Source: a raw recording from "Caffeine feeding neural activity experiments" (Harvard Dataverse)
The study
Five starved, tethered female Drosophila were imaged in 4-min trials before, during and after drinking sucrose alone (one fly), or sucrose with 8 mg/ml (one) or 40 mg/ml caffeine (three), to follow neural activity and behaviour around feeding. Trials of one fly are repeated measures.

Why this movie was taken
It is an unfed baseline of the low-caffeine fly, starved 21-23 h, on an air-supported ball, starting 7 min before its feeding trial; nothing is fed. All neurons express GCaMP6f and tdTomato. Top left: two-photon cross-section of the cervical connective (axons between brain and nerve cord), dorsal up (inferred), about 0.5 µm/px; green GCaMP6f (calcium), magenta tdTomato (anatomy), not motion-corrected. Axons appear as ellipses; the paired giant fibres lie at the dorsal midline. Top right: GCaMP dF/F from a motion-corrected stack: black 0 or less, blue 40%, red 100%, orange 200%, yellow 300%, white 400% or more. F0 comes from this trial's dim frames; residual motion can mimic signal, mainly at edges. Bottom: synchronised side view, head right, scale unknown. 243 frames, 0.986 s each, cover 0-239.5 s; each is a time average, so fast movements blur and steps are unresolved.

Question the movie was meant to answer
What do connective calcium signals and the fly's behaviour look like before feeding, and do they vary together?

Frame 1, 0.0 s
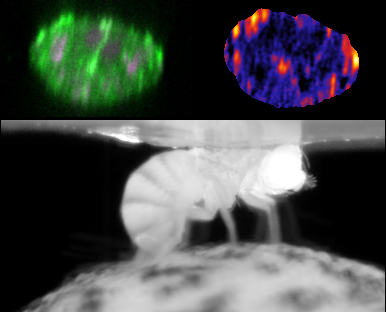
The cervical connective carries nearly all the axons linking the brain to the nerve cord of this hungry fly: descending axons bring commands for walking, grooming and posture, while ascending axons report what the legs and body are doing. Spikes open voltage-gated calcium channels, so GCaMP6f brightens in active axons, slowly enough to blend many spikes, while tdTomato shows anatomy regardless of activity. The trial asks which axons follow behaviour before any sugar or caffeine is given, when hunger would be expected to favour walking and foraging.

The giant fibres, which drive escape takeoff, appear as two large, GCaMP-dim profiles beside the dorsal midline, with dF/F near zero, so they give no sign of activity. Other axons are already raised: clusters on one dorsolateral rim and at the opposite lateral margin reach about 250-350%, and a group near the centre exceeds 100%. The central group is less easily blamed on residual motion than the rim.

The fly is probably already walking, with her abdomen curled down and no visible proboscis extension. The ball's texture is smeared as well as the legs, which leave faint ghosts beside the forelegs and behind the abdomen, so she is turning the ball rather than only grooming. One frame cannot link activity to behaviour.

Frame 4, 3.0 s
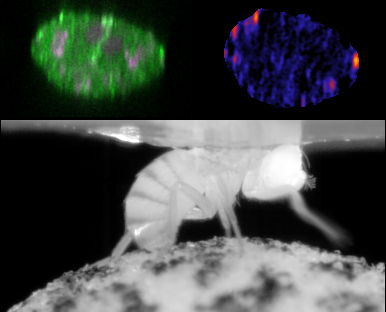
The fly stops walking, and much of the connective activity falls with it. Ball texture smeared by rotation through 1 s is crisp by 2 s, with middle and hind legs planted, so the earlier leg ghosts are best read as walking. The forelegs then reach forward beneath the head and sweep at 2 s, with only slight blur by 3 s. That could be foreleg rubbing or probing, and one side view cannot decide.

The central axon group, above 100% while the ball turned, drops to about 50% by 2 s and 25-40% by 3 s, and the dorsolateral clusters shrink. A fall over a second or two fits GCaMP6f decay once spiking slows. These axons probably carry walking drive or report that the legs are moving; this single stop cannot tell which. The tilted tissue also straightened at the stop, but tdTomato over the central group changes little while its GCaMP6f falls by more than a third, so tissue motion does not explain the drop. The opposite lateral margin stays bright, near 200%, so its axons do not simply follow walking, and the giant fibres remain dim.

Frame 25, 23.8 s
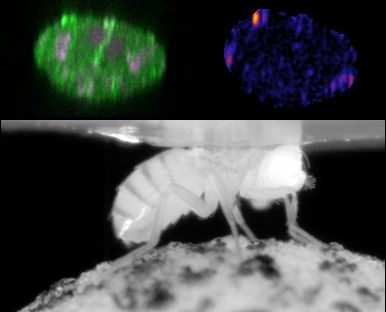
The fly alternates bouts of walking with pauses, and a set of connective axons switches on and off with them. She walks at 5.9 and 9.9 s, with the ball smeared and the legs ghosted, stands by 13.9 s, walks again at 14.8-16.8 s, pauses for about a second at 17.8 s, walks once more to 19.8 s and is planted by 21.8 s. The central group is bright, about 150-200%, when she walks vigorously, near 110% as she slows at 16.8 s, below 50% in the one-second pause, and near baseline in the two longer pauses; right-side lateral axons largely follow. This repetition strengthens the link to walking, and tdTomato over the central group stays level throughout, so a motion artefact is unlikely there. Descending drive and ascending leg feedback would look alike at one-second sampling.

One dorsolateral cluster stays near 200-300% or more through both longer pauses, so it is not tied simply to walking. It is brighter in GCaMP6f with little change in tdTomato, so motion is at most part of it. During these pauses the abdomen lies less curled, and a rounded bulge below the head is probably a partly extended proboscis, perhaps spontaneous probing by a hungry fly. The giant fibres remain dim.

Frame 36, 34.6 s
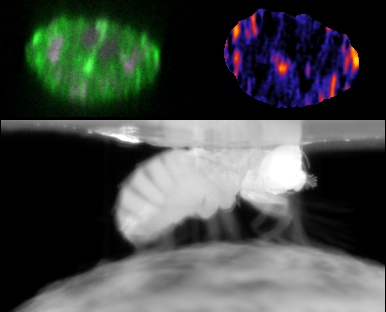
The fly holds still until 29.7 s, completing a rest of about eight seconds, then walks again, and the walking-linked axons stay quiet until she does. Her legs and the ball are fixed and the central group sits near baseline. The bulge below her head enlarges and reaches lower at 28.7 s and is gone at 29.7 s, supporting a proboscis that extends and retracts. Its movement does not engage the central axons, so they do not report movement in general.

The restart is halting. At 30.7 s the ball smears and the central group rises to about 65%; at 31.7 s the ball is crisp again and the forelegs sweep while the other legs are planted, and the group slips to about 50%. It rises to about 150% only at 33.6 s, when all the legs blur strongly, and holds about 170% at 34.6 s. Its level therefore follows full stepping more than a brief shuffle, although calcium building over the first second could contribute. Lateral axons rise too, but more slowly, still climbing at 34.6 s. The persistent dorsolateral cluster, bright through the pause, weakens at 34.6 s as its neighbours brighten. The giant fibres remain dim.

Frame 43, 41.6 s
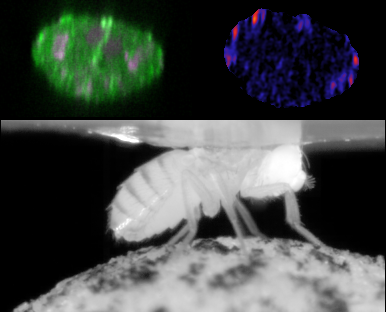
The fly sustains her walking bout to 37.6 s, then stops by 38.6 s, and the walking-linked axons switch off before all her legs are still. While the legs and ball blur strongly, the central group holds near 170-200%. That plateau fits steady drive or feedback better than calcium simply accumulating, although a GCaMP6f balance between calcium entry and clearance would also level off.

At 38.6-40.6 s the ball and rear legs are still but the forelegs continue to sweep; the central group halves at 38.6 s and is at about 30% by 39.6 s. These axons therefore do not report foreleg movement as such; they probably carry locomotor drive or feedback from stepping. The sweeps may be probing or rubbing.

The right lateral-margin cluster fades later, from about 300% at 39.6 s to 100% at 41.6 s, and the opposite dorsolateral margin does the same, perhaps because their calcium clears more slowly or their axons also serve foreleg movement. A small dorsal midline patch is raised most at 38.6 s, as sweeping replaces stepping, and then fades slowly; tdTomato there changes far less than GCaMP6f, so motion alone is unlikely to produce it. The giant fibres remain dim.

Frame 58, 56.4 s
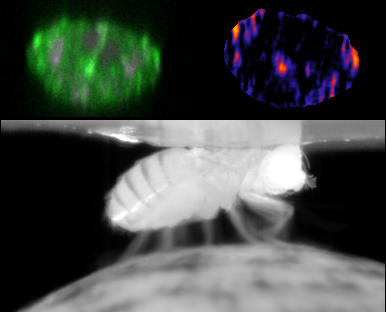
The fly rests for at least ten seconds, the quietest state so far, then walks vigorously again, and the connective follows. From 43.5 to 52.5 s the ball is still and nearly all axons sit near baseline. The bulge below her head enlarges, blurs and shrinks, fitting repeated partial proboscis extension, while a hind leg is repositioned by 51.5 s. Neither engages the central group, so isolated limb or mouthpart movements are not enough; coordinated stepping is probably what matters.

The dorsolateral cluster, bright in earlier pauses, is also near baseline for most of this rest. My earlier view of it as persistent therefore needs narrowing: it may reflect slow calcium decay, posture or arousal lingering between bouts. Two other rim patches, one on each side of the dorsal midline, instead rise together to about 80-90% at 46.5-48.5 s and fade by 50.5 s. GCaMP6f rises there while tdTomato barely changes, so they are more likely a pair of axons briefly active in a resting fly than tissue motion.

Walking begins around 53.4-54.4 s and the central group jumps to about 150% at 54.4 s, nearly its level at 56.4 s when the ball and legs blur and the abdomen is lifted. The lateral margins climb more slowly, from about 100% to 200%. The giant fibres remain dim.

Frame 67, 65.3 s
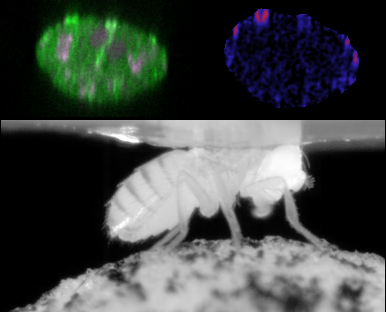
The fly breaks her walking with a spell of foreleg sweeping, steps again, then settles, and the central axons follow the stepping each time. At 57.4-58.4 s the ball slows, her middle and hind legs brace and her forelegs fan ahead of the head; the central group falls from about 150% to 60%. When all her legs blur again at 60.4 s it returns to about 170%. The dip is therefore better explained by interrupted stepping than by fading activity within a bout. The ball slows at 61.4 s and stops by 62.3 s, when the central group is down to about 30% although a foreleg keeps sweeping through 63.3 s. This repeats the earlier dissociation between stepping and foreleg movement.

The lateral-margin groups do the opposite: they strengthen to about 250-300% through the sweep at 58.4 s and outlast walking again. The right one stays near 250-290% through 63.3 s and falls to about 60-70% by 65.3 s, when the forelegs are planted. They may serve the forelegs or posture, and clear calcium over a second or two.

The bulge below the head returns at 63.3 s, probably partial proboscis extension after stopping. A dorsal rim patch and one on the opposite dorsolateral rim, the pair seen in the last rest, reach about 70-110% at 64.3-65.3 s. The giant fibres remain dim.

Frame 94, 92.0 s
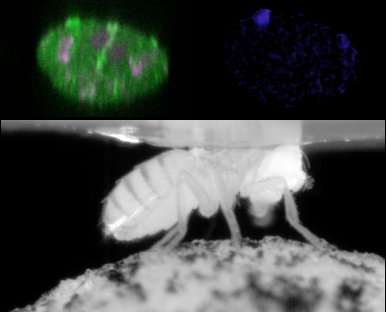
The fly stays at rest, with the ball still and her legs planted until a faint ghost of one leg appears at 92.0 s, and the central axon group stays near baseline throughout. This longer pause strengthens its link to stepping: the proboscis bulge persists and reaches lower, blurred, at 92.0 s, and the abdomen shifts and curls slightly, without recruiting it.

Two rim patches behave differently: one beside the dorsal midline and one on the opposite dorsolateral rim. Near baseline at 79.2 s, they climb together from 83 s to about 100% at 87.1 s, dip together at 89.1 s, rise again at 90.1-91.0 s and fade by 92.0 s. They rose as a pair in an earlier rest too, and they are not the cluster that stayed bright between the first bouts. GCaMP6f rises there while tdTomato stays within about a tenth, so motion is unlikely. They are probably a bilateral pair, or two axons sharing an input, carrying posture, arousal or mouthpart signals. Some ascending neurons in other flies ramp up over trains of proboscis extensions made at rest (PMC10076225), but here the patches are weak when the proboscis reaches furthest, and no visible movement marks their rises. The giant fibres stay dim, so nothing suggests escape drive.

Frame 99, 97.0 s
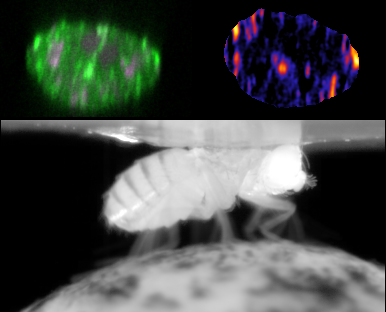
The fly breaks her long rest and resumes walking, and the central axon group switches on with her. It reaches about 90-100% as the legs and ball begin to move at 93.0 s and about 150% at 94.0 s. At 95.0 s the ball slows, the forelegs fan and the group falls to about 50%, then returns to about 150-200% when stepping and ball motion strengthen. Following so brief a lull argues against slow calcium build-up and supports drive or feedback tightly tied to stepping, though sampling cannot show which leads.

Lateral-margin groups on both sides rise too, but later: they are still below 50% at 93.0 s, keep about 100% through the lull and reach 250-300% by 97.0 s, again consistent with slower calcium kinetics or a more sustained motor state.

The proboscis bulge disappears by 94.0 s, reappears smaller in the lull and is gone again at 96.0 s. In other flies, sugar-taste and feeding circuits recruit neurons that switch off descending walking commands (PMC11446846); this alternation fits, but does not prove it here. The giant fibres remain dim.

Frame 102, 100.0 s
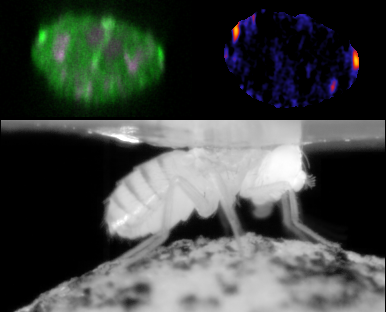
The fly ends this walking bout and settles, and the stepping-linked axons switch off with her. The central group holds near 150-200% at 98.0 s, when the ball and legs blur most, falls to roughly 50-100% at 99.0 s and is near baseline at 100.0 s. At 99.0 s the middle and hind legs are nearly placed while the ball is still smeared, so the ball may be coasting or being rocked. The central signal therefore probably follows stepping more closely than ball rotation, although each view averages a second. Faint foreleg ghosts persist as it fades, as at earlier stops.

The lateral axons separate. The right ventrolateral group drops from about 200% to 100%, while small clusters at both lateral margins stay near 200-300%. Slow calcium clearance or a lingering motor or postural state could explain this; rim motion remains possible.

The bulge below the head reappears at 100.0 s, probably partial proboscis extension, again after walking stops. The giant fibres remain dim.

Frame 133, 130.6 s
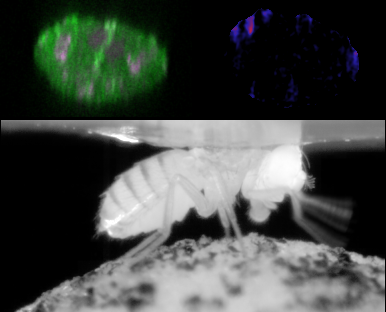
The fly rests for roughly 28 seconds, then moves her forelegs without walking, the cleanest separation yet of limb movement from stepping. Until 127.7 s her legs and the ball hold their positions and nearly all axons sit near baseline. The lateral-margin clusters, at 200-300% at 100.0 s, are quiet by 104.9 s, fitting residual calcium after walking. One dorsolateral patch, which had risen in the earlier rest, flashes to about 150% at 102.9 s without visible movement. The proboscis stays partly extended, blurred at its tip at times, without recruiting the central group.

From 128.7 to 130.6 s the forelegs sweep broadly ahead of the head while the other legs stay planted and the proboscis reaches lower. The central group remains at baseline, so it probably carries stepping drive or feedback. The dorsolateral margin reaches about 100-130% at 129.6 s and the opposite margin about 80%, with tdTomato there nearly unchanged, so these are probably foreleg or postural signals. Ascending neurons confined to the foreleg segment report foreleg-dependent behaviours in other flies (PMC10076225). This is the same right margin that outlasted walking at earlier stops, so its foreleg role is strengthened; the right ventrolateral group stays dim, fitting a tie to walking. The sweep may be reaching or grooming. The giant fibres remain dim.

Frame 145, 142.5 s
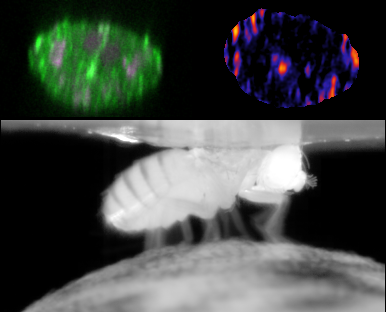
The fly rests for about eight more seconds, then launches into vigorous walking, and the stepping-linked axons come on again from an almost silent connective. After the foreleg sweep ends at about 131.6 s, the dorsolateral and opposite-margin signals fade within a second or two. This fits a foreleg or postural role, although a dorsal rim patch, the one seen during earlier rests, instead rises as the sweep ends, to about 75% at 131.6-132.6 s, and fades by 136.6 s.

At 140.5 s a middle leg is ghosted while the ball stays still, yet the central group remains near baseline. Shifting one leg is therefore not enough to engage it, and there is no sign of an early build-up at this sampling. At 141.5 s the ball begins to smear and the central group is already at about 120-140%, while the lateral margins are only near 50-60%; by 142.5 s all the legs blur, the abdomen lifts and the central group reaches about 170-180%, also standing out in the GCaMP6f image. The margins then climb to about 160-230%. The central axons thus join the first second of stepping, and the margins follow more slowly. The right ventrolateral axons rejoin, as expected if they serve walking.

The proboscis bulge, present throughout the rest, is gone during walking. The giant fibres remain dim.

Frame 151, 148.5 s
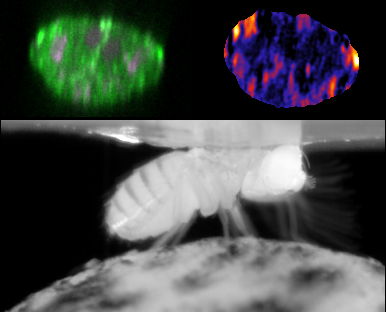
The fly shifts from vigorous walking to sustained foreleg sweeping, and the connective changes pattern rather than going quiet. The central group holds near 180-200% through 143.5 s, fades at 144.5 s as the forelegs begin to fan ahead of her head, and is down to patchy 40-100% signal from 145.5 s. Her middle and hind legs still shift and the ball still turns, more slowly, so occasional leg movement and ball rotation do not fully engage these axons. They are probably tied to coordinated, vigorous stepping.

Dorsolateral and opposite-margin clusters hold at about 300-400%, echoing the foreleg sweep at 130.6 s. The repeat favours a foreleg or postural role. A dorsal midline patch also reaches 70-100%, unlike in that earlier sweep, and a weak rise spreads across much of the connective. Both are larger than during the walking just before, and GCaMP6f rises while tdTomato across the connective stays level, so they are unlikely to be motion or a focal shift; they may reflect arousal or effort when the forelegs sweep against a moving ball. With her hind legs stretched back, she may be reaching or pushing rather than grooming; treadmill pushing is a recognised behaviour of tethered flies (PMC10076225). The giant fibres remain dim.

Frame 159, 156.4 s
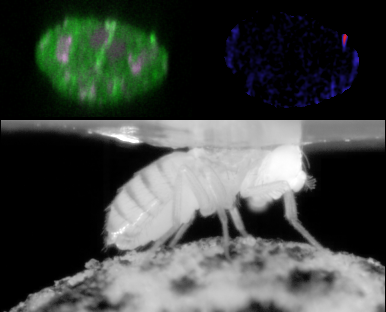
The fly stops shifting the ball, keeps moving her forelegs for a few seconds, then rests, which separates the foreleg-linked signals from the wider activity. By 149.4 s the ball is crisp and her middle and hind legs are planted, while the forelegs are held forward close together and blurred through 150.4 s, then fan more widely at 151.4 s. The close, forward posture makes foreleg rubbing more likely than the reaching or pushing I favoured earlier, with a wider stroke or reach before she sets them down.

The weak widespread rise and dorsal midline patch fade largely by 151.4 s, before the sweep ends, so they fit leftover walking activity or effort better than foreleg movement alone. The dorsolateral and opposite-margin clusters stay near 300-400% through the sweep, then decline after the forelegs plant at 152.4 s, losing about two-thirds by 154.4 s and nearing baseline by 156.4 s. This third pairing strengthens a foreleg or grooming role, with calcium clearance over a couple of seconds probably explaining the lag.

The proboscis bulge returns by 153.4 s. The dorsolateral patch that flashed in earlier rests reaches about 100% at 156.4 s without any movement, with tdTomato little changed, so it is probably a brief burst. The giant fibres remain dim.

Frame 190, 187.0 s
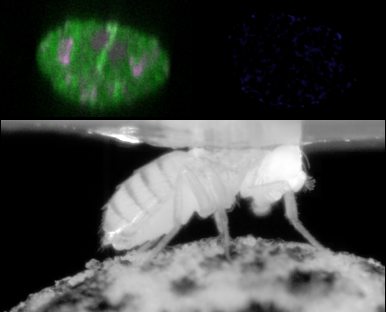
The fly settles into a rest of about 30 seconds, the longest so far, and the connective falls to its quietest level. The ball and the near foreleg hold their positions, and dF/F ends at little more than faint speckle, with the central, lateral and dorsolateral groups all near baseline. Because F0 comes from the trial's dim frames, this means activity near its floor, not that the axons are silent; tonic firing would be hidden.

The rest is not complete stillness. At 167.3 s the far middle leg is ghosted, and by 168.2 s it lies behind the near one; the hind legs and abdomen shift slightly over the following seconds, and the proboscis bulge persists, reaching somewhat lower. The central group ignores these adjustments, staying below about 20%, again fitting axons tied to coordinated stepping. One dorsolateral patch does flash to about 90% at 168.2 s, as the leg settles, and the dorsal patch on the other side rises weakly to about 60% at 173.2 s. GCaMP6f brightens there with little tdTomato change. These are the patches that flickered in earlier rests, so they may carry leg-adjustment, postural or arousal signals, although most of their flashes came without visible movement.

The isolated patch seen at the start of this rest is gone by 161.3 s, so each of its episodes is brief. The giant fibres remain dim.

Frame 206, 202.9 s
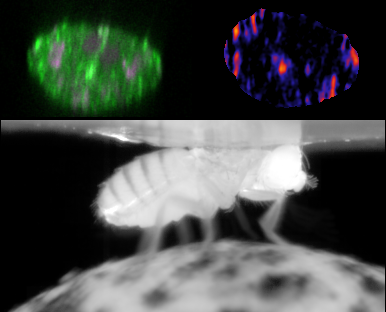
The fly ends her longest rest, about 48 seconds since her forelegs were planted, and bursts into vigorous walking, taking the connective from its floor to broad activity. Through 199.9 s her legs and the ball are fixed and dF/F is almost blank, so no slow build-up is visible before she starts. Small dorsal and dorsolateral rim patches flicker weakly up to 198 s without any change in posture, at the sites that flashed in earlier rests.

Movement starts with the body: her abdomen blurs at 200.9 s while the connective is still at its floor. At 201.9 s the abdomen swings up, the hind legs and a foreleg blur and the ball starts to turn, and the central group reaches about 45-50%. By 202.9 s all her legs and the ball blur and the group is at about 150-160%, also bright in the GCaMP6f image. Nothing in these axons is therefore seen to precede the first body movement, although a few spikes within one second would not show, so drive and feedback stay unresolved. The level matches bouts after much shorter pauses, so its strength seems set by stepping rather than by rest length.

Lateral-margin and right ventrolateral axons lag, near 10-40% at 201.9 s and about 100-180% at 202.9 s. The proboscis bulge disappears again with walking. The giant fibres stay dim, so nothing suggests an escape command started this bout.

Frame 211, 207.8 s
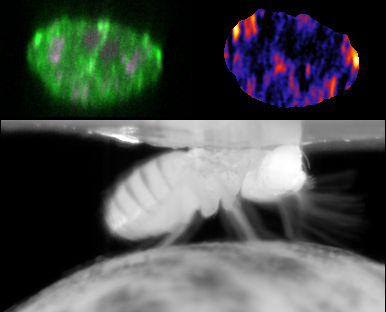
The fly switches between stepping and sweeping her forelegs, and the connective carries both patterns in overlap. By 204.9 s her forelegs fan through the air, her middle and hind legs brace and the ball slows; the central group drops from about 150-160% to about 60%. It recovers to roughly 90-140% as stepping and ball motion return at 205.9-206.8 s, again following coordinated stepping within about a second.

The dorsolateral and opposite-margin clusters instead strengthen to about 280-350% by 207.8 s, when the sweep returns. This further pairing supports a foreleg or postural role. The wide fan with a moving ball looks more like reaching or pushing than rubbing, so they are probably not specific to grooming.

At 207.8 s the ball still turns, the central group is broad and patchy near 100%, and a weak rise spreads across the connective, with a dorsal midline patch. This repeats the 148.5 s pattern, perhaps reflecting effort or arousal. GCaMP6f is up by nearly a fifth across the connective with tdTomato level, so tissue motion is unlikely to be its source. The giant fibres remain dim.

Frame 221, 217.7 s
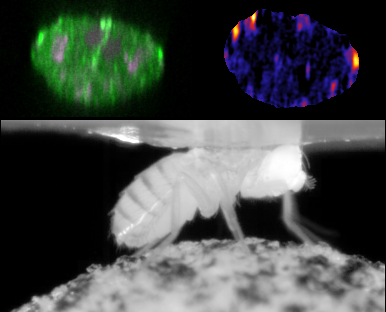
The fly moves back and forth between foreleg sweeping and stepping, then settles, and her central axons swing with the stepping while the margin axons hardly change. At 209.8-210.8 s her forelegs fan over a slower ball, with the central group at about 40-50% and the dorsolateral and opposite-margin clusters near 270-340%. At 212.8 s all her legs blur and her abdomen lifts: the central group rises to about 180%, and by the sweep's return at 214.8 s it is back near 50%. The margin clusters vary by only about a tenth throughout, so they are sustained across both actions rather than alternating with the central group. At 215.7 s the ball smears strongly, yet the central group stays near 100%, so it does not simply track ball rotation.

A dorsal midline patch, about 50% in the vigorous stepping at 212.8 s, nearly doubles with the sweep at 214.8 s, and the weak widespread rise grows with it. TdTomato changes much less, so this weakens my effort explanation and favours a sweep-related state.

The ball and rear legs are still by 216.7 s, and by 217.7 s the central group is down to about 25%. One foreleg still moves, and the foreleg-linked clusters stay near 230-270%. The giant fibres remain dim.

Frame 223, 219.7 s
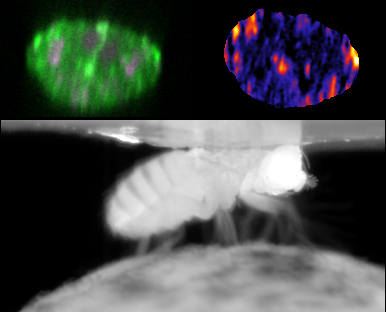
The fly resumes walking within about a second of her last stop, and the stepping-linked axons rejoin foreleg-linked axons that had not yet switched off. At 218.7 s all her legs and the ball blur and the central group climbs from near baseline to about 100-150%. By 219.7 s her abdomen is raised, her forelegs sweep widely ahead of her head, and the group reaches about 200%, also standing out in the GCaMP6f image.

This two-step rise may reflect walking that began partway through the first one-second average, or calcium still building. The dorsolateral and opposite-margin clusters stay near 300% or above, so the two populations can be active together rather than strictly alternating, as expected if stepping and foreleg sweeping overlap within a second.

Right ventrolateral axons strengthen to about 200%, again joining walking, and a left lateral patch brightens, though the tissue has shifted. The giant fibres remain dim.

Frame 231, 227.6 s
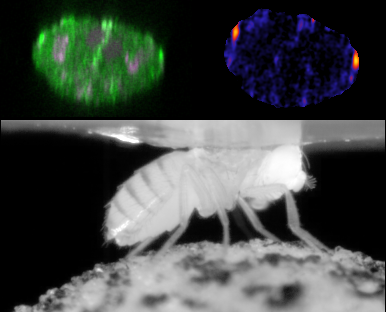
The fly's stepping winds down, her foreleg sweep outlasts it, and then she rests, with the connective switching off in the same order. At 220.7-221.7 s all her legs blur and the central group is near 180-200%. By 222.7 s her middle and hind legs slow while the forelegs fan ahead, and it falls to about 110-130%; it holds there while stepping briefly strengthens at 223.7 s, then drops to about 60% at 224.7 s. By 225.6 s the ball is still and it is near 30%, and by 226.6 s it is near baseline although foreleg ghosts remain.

The right ventrolateral axons also stay raised through 225.6 s, halve by 226.6 s and are nearly off by 227.6 s, a second behind the central group, again fitting walking. The weak widespread rise is highest at 222.7-223.7 s, then shrinks while some sweeping continues, so sweeping alone probably does not explain it.

At 227.6 s the forelegs are planted, and the foreleg-linked clusters have shrunk to one patch at each margin, near 200-250%, probably clearing calcium or a postural state. A middle leg moves as the bout ends without holding up the central group. The proboscis bulge is back. The giant fibres remain dim.

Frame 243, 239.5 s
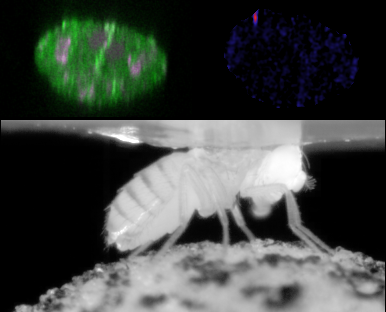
The fly ends the trial at rest, and the foreleg-linked axons are the last of the walking and sweeping groups to quiet. The marginal patches fall from about 200-250% to 80-100% by 229.6 s and are near baseline by 235.5 s. With the forelegs planted throughout, slow calcium clearance, over a second or two, probably explains this tail. A neighbouring right dorsolateral patch behaves differently: it appears only at 229.6 s, holds near 100% to 231.6 s and then fades. It is the patch that flashed in earlier rests, and tdTomato there does not change, so it is probably a fresh burst rather than a residue. Smaller dorsal rim patches flicker at 237.5 and 239.5 s, too briefly to assign.

A middle leg, ghosted at 227.6 s, is set further back by 229.6 s, and the proboscis extends lower, its tip blurred. Neither clearly recruits the central group.

Before feeding, then, connective activity and behaviour do vary together: central axons follow coordinated stepping, lateral-margin axons are strong in both walking and foreleg sweeping and switch off more slowly, a small dorsal pair flickers at rest, and the giant fibres stay dim. Command and feedback remain unresolved at one-second sampling, and one trial of one fly gives only her own baseline, not a measure of caffeine's effect.

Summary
The cervical connective links the fly's brain and nerve cord: descending axons carry motor commands and ascending axons report body state. Spiking admits calcium, brightening GCaMP6f. This hungry fly alternated walking, foreleg sweeping and rest, and her axons followed in partly separate groups. A central group rose to about 150-200% in vigorous walking (5.9-10.9, 15.8, 19.8, 33.6-37.6, 56.4, 60.4, 96-98, 142.5-143.5 s) and fell to about 50% or less within about a second or two of stopping, even in one-second lulls (17.8, 95.0 s). It stayed quiet when she moved only her forelegs (128.7-130.6 s) or shifted one leg (140.5, 167.3 s), so it probably carries coordinated stepping drive or feedback. Lateral-margin clusters, one dorsolateral and one opposite, were equally strong in walking and in foreleg sweeping (57-59, 145-151, 207-217 s); they rose and fell a second or two later. Long rests (43-53, 157-200 s) took the connective to its dF/F floor, until walking at 201.9-202.9 s recruited it broadly. She ended at rest. The giant fibres stayed dim, giving no sign of escape drive.

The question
Yes, they vary together in this trial. The central group's calcium follows ball motion within the same one-second average (correlation about 0.9), while the lateral margins trail by 1-2 s. Foreleg movement without walking at 129.6 s leaves the central group at baseline and the margins raised, so different axons follow different actions. TdTomato over the central group stays nearly level while GCaMP6f almost doubles, so this is calcium rather than tissue motion; rim signals are a little less certain. In unfed trials of two other flies, many axons, including central ones, also follow ball motion. The movie does not show whether activity drives movement or reports it, because each frame averages about a second. One trial gives this fly's baseline, not a caffeine effect.

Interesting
First, a rounded bulge, probably a partly extended proboscis, appears in most rests and disappears in vigorous walking (present at 130.6 and 239.5 s, absent at 56.4 and 202.9 s). In other flies feeding circuits recruit neurons that switch off walking commands (PMC11446846). The pattern is fairly secure, the cause is not; a front view of the head while walking is optogenetically started or stopped would test it.

Second, two rim patches on opposite sides of the dorsal midline, distinct from the walking and sweeping clusters, rose together in rests (46.5-48.5, 83-91 s), and one flashed alone at 102.9, 156.4, 168.2 and 229.6-231.6 s. TdTomato there barely changed, and most episodes had no visible movement. Posture, arousal or mouthpart signalling are possible. Confidence is moderate that the signal is real, low about its meaning; sparse driver lines and tracking of abdomen and proboscis would help.

Third, after 48 s of rest her abdomen moved at 200.9 s with the connective at its floor, central activity began with the ball at 201.9 s, and its level matched bouts after shorter pauses. Stepping itself may set it. Confidence is moderate; faster imaging with leg tracking would reveal which leads, and silencing identified descending or ascending neurons would test their role.

